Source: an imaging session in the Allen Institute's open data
# Slow waves, a rising baseline and late bursts: how one motor cortex neuron moved a water port

In this session one neuron in a mouse's motor cortex controlled a water port, and by the end the mouse was earning water on four trials in five. It would be natural to conclude that the neuron had learned to fire on demand. The recording gives little support to that.

For most of each trial the neuron's signal rose and fell with a slow wave shared by the whole imaged patch, and the port crept forward when measurement noise lifted the crests over threshold. Success improved late in the session in good part because the neuron's resting fluorescence rose toward that threshold. Its large bursts came with a surge of activity across the patch, mostly once the port was near, and increasingly they peaked after it had arrived. Four other cells did something different: they faded during drinking and rebounded at about the time it ended.

## The circuit and the task

Excitatory neurons in layer 2/3 of primary motor cortex combine sensory and long-range input, excite one another, and drive the layer 5 cells that carry motor output. Here 26 of them, picked by the experimenter, were followed about 125 µm below the surface, at the top of that layer. The mouse was a six-month-old female expressing the slow calcium indicator GCaMP6s in excitatory cells. Activity is given as ΔF/F, the rise in fluorescence as a multiple of the resting level.

One cell was the conditioned neuron. After a start tone, its fluorescence above a fixed threshold stepped the port toward the mouth, faster the brighter it was. Nine steps, about 6 mm, within 10 s made a hit, and a lick then released water. The next trial waited until the neuron had fallen below threshold. The mouse scored 74 hits in 118 completed trials over 30 minutes. The threshold was lowered by a fifth around trial 19 and then left alone.

In published work on this task, the conditioned neuron's activity on average doubles within 40 trials while most neighbours change little (Daie et al., 2026, preprint). This session had an extra ingredient: blue light after every trial, during which the cells could not be seen.

Each cell's signal also contains light from the surrounding axons and dendrites, the neuropil. The "shared signal" below is the median of the 25 other cells. It probably reflects that neuropil at least as much as their own spikes.

## What this session shows

### 1. A slow wave sets the timing of the port's steps

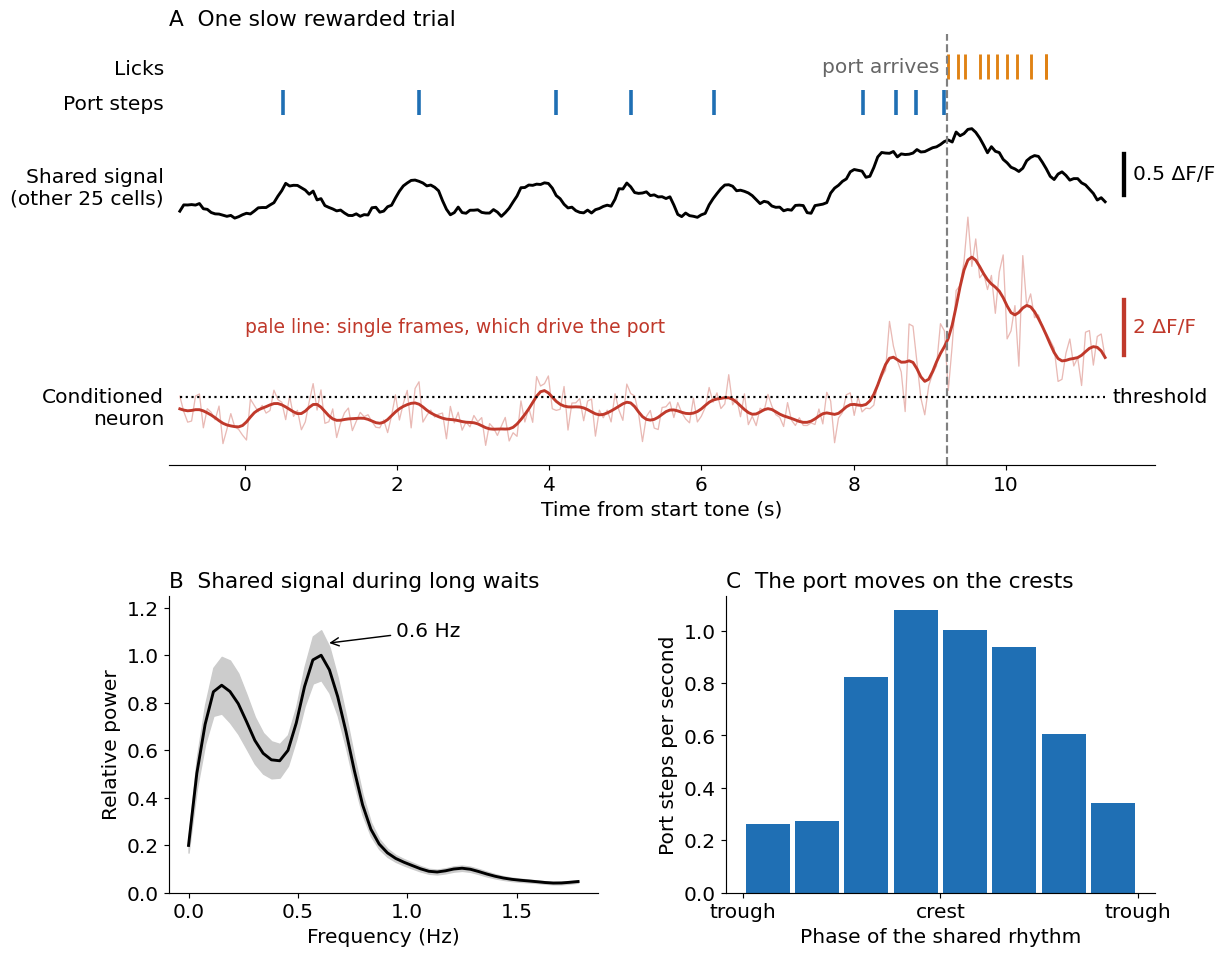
While the mouse waited, the patch brightened and dimmed at about 0.6 Hz, one cycle every 1.65 s, on top of slower swings. All 26 cells rode the wave together, within 0.2 s of one another. From trough to crest it spanned about 40% of resting brightness in a typical cell and 54% in the conditioned neuron. The rhythm was loose: the correlation between one cycle and the next was near zero in the first 30 trials and about 0.2 in the last 38.

The port inherited this beat. More than half of all steps came during waiting, away from the final approach. Of those 496 steps, 72% fell in the crest half of the cycle, against 48% when step times were shuffled. The port took about 1.1 steps per second near the crest and 0.3 around the trough. The wave decided when the port moved more than how far, since flattening it changes the predicted average pace by only about 3%.

Most of these steps needed no burst from the neuron. The port responded to single imaging frames, whose noise, about 0.5 ΔF/F, was as large as the wave. During waiting, 72% of threshold crossings lasted just one frame. Without that flicker, the predicted waiting pace falls by about 70%.

The port did not create the wave. Fluctuations of similar size were present before the task began, though with a less sharply defined period. Brain motion is also a poor explanation. Every cell moved in the same direction, and each wave rose faster than it fell, as calcium signals do. Displacement, measured only about once a second, correlated at most 0.3 with the shared signal and 0.1 with the wave itself.

The probable source is synchronized synaptic activity in a quiet animal. Neuropil calcium follows the local field potential under anaesthesia (Tort-Colet et al., 2023). Deep motor cortex neurons show large, slow voltage swings in quiet wakefulness, although at a faster 1.5–4 Hz (Schiemann et al., 2015). Some related indicator lines also produce recurring epileptiform events (Steinmetz et al., 2017). The smooth waves here look more like a state rhythm, but without an electrical recording that remains a judgement.

### 2. A brighter baseline carries much of the late recovery

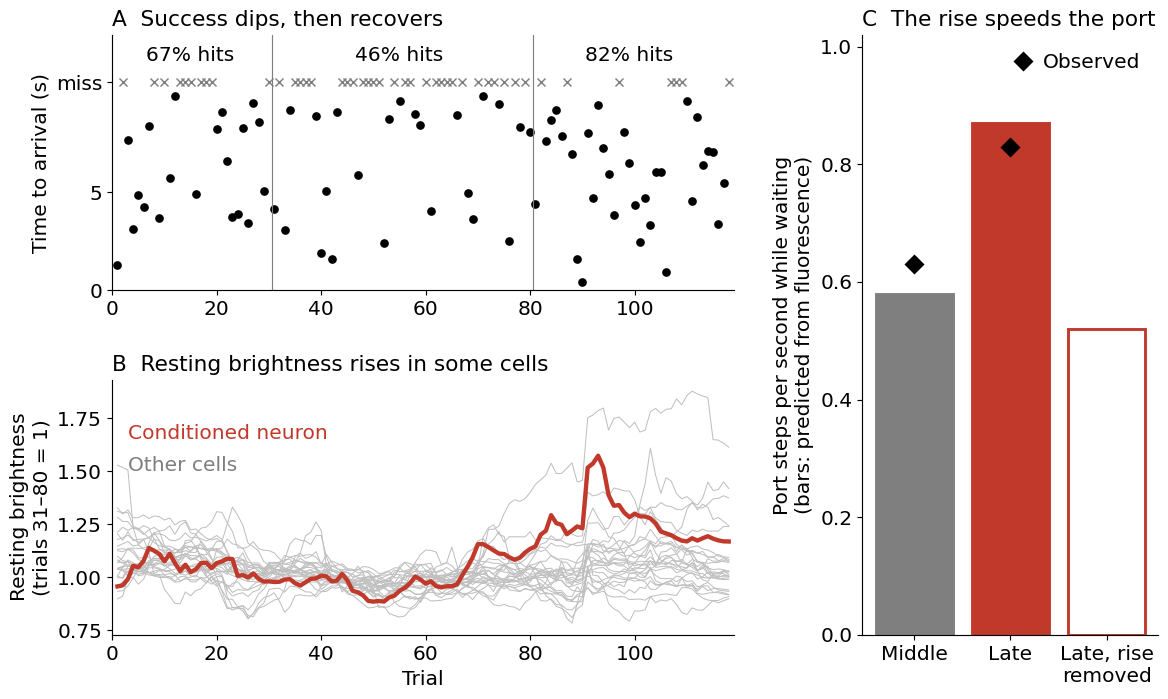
The conditioned neuron showed none of the usual early growth. Its mean activity during trials drifted slightly downward over the first 40, though not significantly. Hits fell from 67% in trials 1–30 to 46% in trials 31–80, when large bursts came about half as often, and then climbed to 82%. These divisions were drawn by eye, but the swings exceeded chance even allowing for that (p = 0.03). The late rate was not reliably better than the start (p = 0.17).

From about trial 67 the neuron's resting fluorescence began to rise, and in the late trials it stood 26% above its level in the middle ones. In the middle of the session the cell had to brighten by about 120% to reach threshold. Late on, 74% was enough, so waves and noise crossed more often. The port's pace during waiting went from 0.63 to 0.83 steps per second. That matters, because a hit needs an average of 0.9.

The relation between brightness and port speed predicts 0.87 steps per second for the late trials. With the baseline rise taken out it predicts 0.52, no better than the middle of the session. The rise thus accounts for the whole gain during waiting, and for about half of the gain when the final approach is included.

The rise was only a partial return. In four minutes recorded before the task, the neuron had rested 46% above its mid-session level, against 20% for a typical cell. At the final threshold, its spontaneous activity then would already have brought the port in on about four trials in five.

Nor was the late change unique to the conditioned neuron. Five other cells brightened by 22–69%, while the typical cell gained about 7%. Steady low-rate firing in a subset of cells would look like this, and could be a real way of solving the task. A small shift of tissue relative to the imaging plane would look the same. Measured drift was under 2 µm sideways and about 0.1 µm in depth, which argues somewhat against a shift but does not exclude one.

### 3. The patch surges as the port nears, and the conditioned neuron peaks late

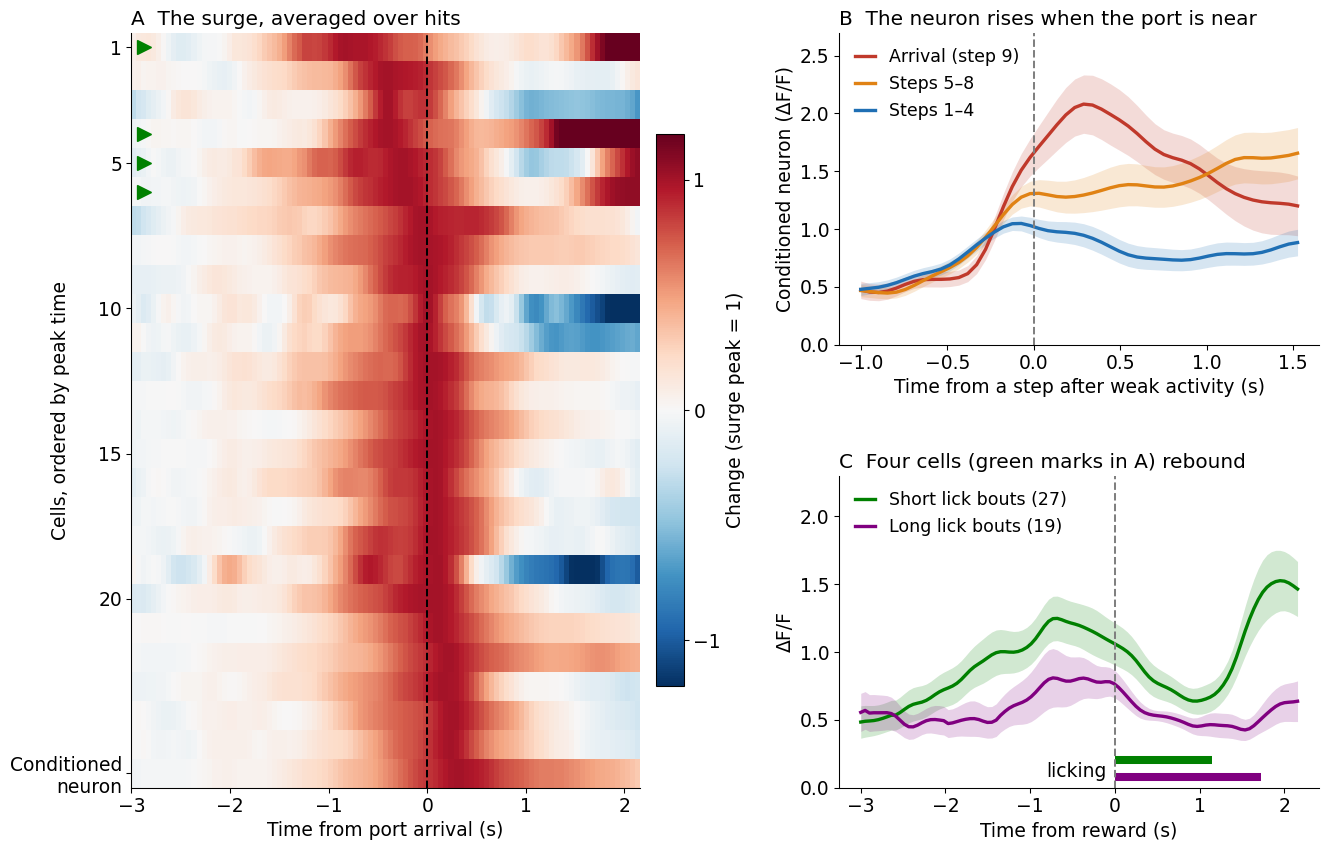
Hits typically ended in a surge. The shared signal reached half its height 0.8 s before the port arrived and peaked 0.1 s after. Twenty-four of the 26 cells rose significantly, the typical one by 0.5 ΔF/F and the conditioned neuron by 1.9. Much of this breadth is probably neuropil. Only five cells, including the conditioned neuron, rose significantly beyond their share of the common signal.

The cells peaked in a fairly repeatable order, from 0.8 s before arrival to 0.3 s after it (rank correlation 0.64 between alternate hits), although 20 of them fell within 0.2 s of the shared peak. Over the whole session the conditioned neuron was among the last, 0.2 s after the shared signal (95% interval 0.1–0.4 s). On 49 of the 73 hits with prompt drinking, its fluorescence peaked after arrival. The indicator lags the spikes, however, and the average rose most steeply 0.2 s before arrival.

Some rise around arrival is guaranteed, since the neuron's fluorescence is what moves the port. But the port's position also mattered (panel B). On 24 hits the neuron averaged only 0.74 ΔF/F in the second before arrival, and then 1.69 over the next 1.5 s. After equally weak activity at steps five to eight it did much the same, averaging 1.43. After the first four steps it stayed at 0.83. The shared signal showed the same contrast, about 0.6 with the port near and 0.35 with it far away.

The surge probably accompanies movement, such as getting ready to drink. On 43 of 74 hits the mouse made contact before the port arrived. The brain also shifted about 1 µm in depth around that moment, a hint of body movement. Reward was not required, since 18 bursts well away from any arrival came with nearly as large a surge. A plausible loop is that the nearing port prompts a movement, the movement recruits the conditioned neuron, and the neuron pulls the port the rest of the way. Touch, movement and reward expectation coincide here and cannot be separated.

### 4. Four cells rebound as drinking ends

The mouse drank in bouts of about 11 licks lasting 1.3 s. Most cells faded during the bout and stayed low. Four instead dipped and then rose again, by 0.56 ΔF/F on average between one and two seconds after reward (panel C above). The same four were picked out independently by odd and even hits, although each responded on only about a quarter to a third of hits.

The rebound depended on how long the mouse licked. When bouts ended within 1.25 s, it was 0.84 ΔF/F. When bouts outlasted 1.45 s, it was only 0.11 over the same interval (rank correlation with bout length −0.37, p = 0.001). The blue light began about 2.3 s after reward, so a later rebound after long bouts would have been hidden. Individual rebounds came about 1.4 s after reward, near the typical last lick, but their timing did not track that lick from trial to trial (rank correlation 0.08).

These four were also among the six earliest cells in the surge, peaking 0.2–0.8 s before arrival, though only one clearly rose beyond the shared signal then. One guess is that they serve a posture or paw movement that often follows a short drink. Another is that licking inhibits them, but the loose timing argues against a simple release at the last lick.

### 5. Over the session, the burst moves to after arrival

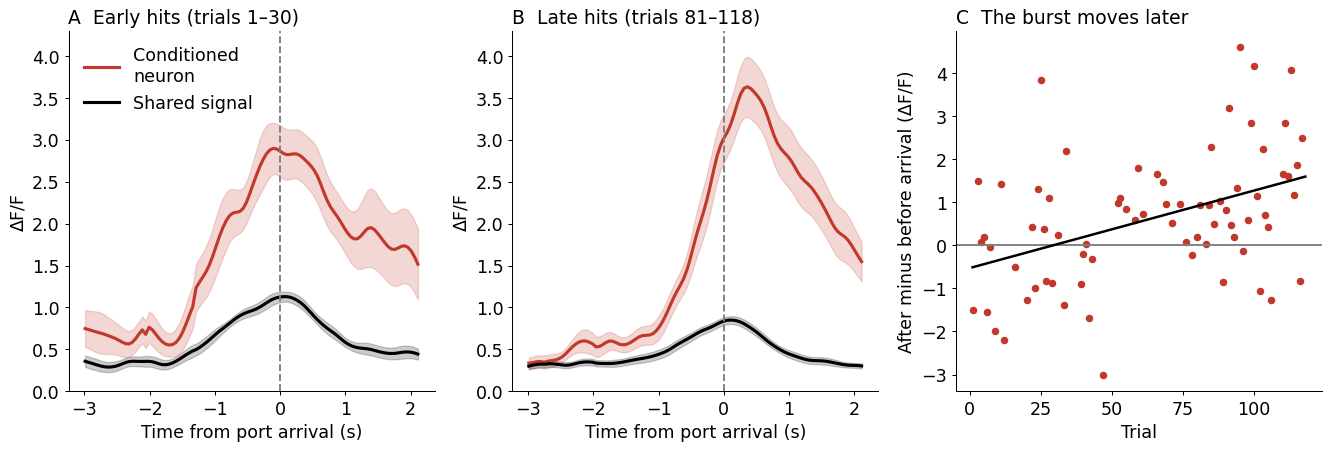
On early hits the conditioned neuron reached half its peak 1.0 s before arrival and peaked slightly ahead of the shared signal. It was about equally active in the last second of the approach and the first 1.5 s after it, at 2.4 and 2.3 ΔF/F above its current baseline. Middle hits were weaker, at about 1.6 and 1.9. On late hits it reached half its peak only 0.4 s before arrival, and the two values were 1.7 and 3.0.

This tilt toward the period after arrival grew across the session (rank correlation with trial number 0.43, p < 0.001), and only one other cell shifted as consistently. It held when the trials with the higher threshold were left out. It also held after allowing for trial length, lick count and the shared signal. The shared surge itself shrank somewhat, so the change was not a general increase in excitement.

The change in timing is firmer than any change in size. Activity after arrival was larger in late trials than in middle ones, but not reliably larger than at the start. Large bursts that began while the port was still far away became, if anything, rarer: nine in the early trials and three in the late ones, over similar waiting times. Those that began with the port at least four steps in numbered nine and nineteen, roughly in proportion to the time the port spent there.

One likely contribution is the easier task. Early on, the neuron had to burst to bring the port in. Later the port drew near on small fluctuations, and the burst could become more a response to its approach. That is not the whole explanation, since most of the trend remained after allowing for the baseline or for how near the port already was. Conditioned neurons also gain activity during reward in mice that learn this task (Daie et al., 2026, preprint). Reward may strengthen inputs that are active during drinking, but this session cannot show that.

### 6. The conditioned neuron has a standing partner and can stay on without reward

Once the shared signal is set aside, most pairs of cells were unrelated (median correlation −0.04). One cell, however, tended to burst with the conditioned neuron. Their correlation was 0.57 over the task, though only 0.1 during waiting. It was 0.53 before the task, when a second cell was about as closely linked. Their frame-to-frame noise was nearly independent (0.05), so they were not duplicate measurements of one spot. The partnership preceded the day's conditioning and may reflect common input.

Both cells showed their range about 22 minutes in. After the reward on trial 90, the conditioned neuron stayed above threshold for 82% of a 42 s stretch, which held up the next trial. It averaged 2.6 ΔF/F, against 0.4 during ordinary waiting, and its partner averaged 1.9 against 0.2. The port registered 92 contacts and gave no water.

Fresh water is therefore not needed to drive these cells hard, and licking does not seem to be the driver either. Sixty-three of the contacts came in the last 12 s, when the conditioned neuron's activity halved and its partner's fell by four fifths. Some other sustained movement, such as grooming, is a reasonable guess. This was a single episode. It adds to the peak in resting brightness near trial 90, but the baseline had begun rising some 20 trials earlier.

### 7. The tone, the last outcome and the blue light leave little immediate trace

The start tone, which came as the port withdrew, did not recruit the conditioned neuron, whose activity changed by 0.02 ΔF/F. No other cell responded reliably either. Conditioned neurons in this task are normally chosen for weak responses at trial start, and this one showed none over the session as a whole.

Hits were a little more common after a hit than after a miss, 66% against 56%. That difference was within chance, and it vanished once the slow changes across the session were allowed for. There was no sign that one outcome adjusted the next attempt.

The blue light lasted a median of 2.4 s and covered 16% of the session. Its length was set at about a fifth of the preceding trial's duration. When the cells could be measured again, 1.2–2 s after it ended, the shared signal was 0.25–0.27 ΔF/F, close to the 0.28 of ordinary waiting. Longer exposures did not predict the next trial's duration or the neuron's early activity (correlations 0.02 and 0.05).

The mouse had received two cortical injections, but the records name neither the material nor the purpose of the light. A steady dose delivered between trials would suit a slow-acting tool, such as a light-activated blocker of plasticity, or a control for one. That is a guess. With no light-free trials for comparison, the absence of early learning cannot be attributed to it.

## What to take from it

In this one mouse, the fluorescence of a single layer 2/3 neuron carried three things on three timescales. Its baseline moved over minutes and supplied about half of the port's late gain in speed. A wave shared with the whole patch timed the port's steps from second to second. Its own bursts rode on patch-wide surges, came most readily when the port was near, and shifted from the approach into the drink.

The port responded to all three alike, and to measurement noise as well. Rewards recovered although the neuron's bursts in the second before arrival stayed below their early size. The main open question is whether the brighter baseline was steady firing that the circuit had learned to produce, a return toward its state before the task, or a drift that happened to pay.

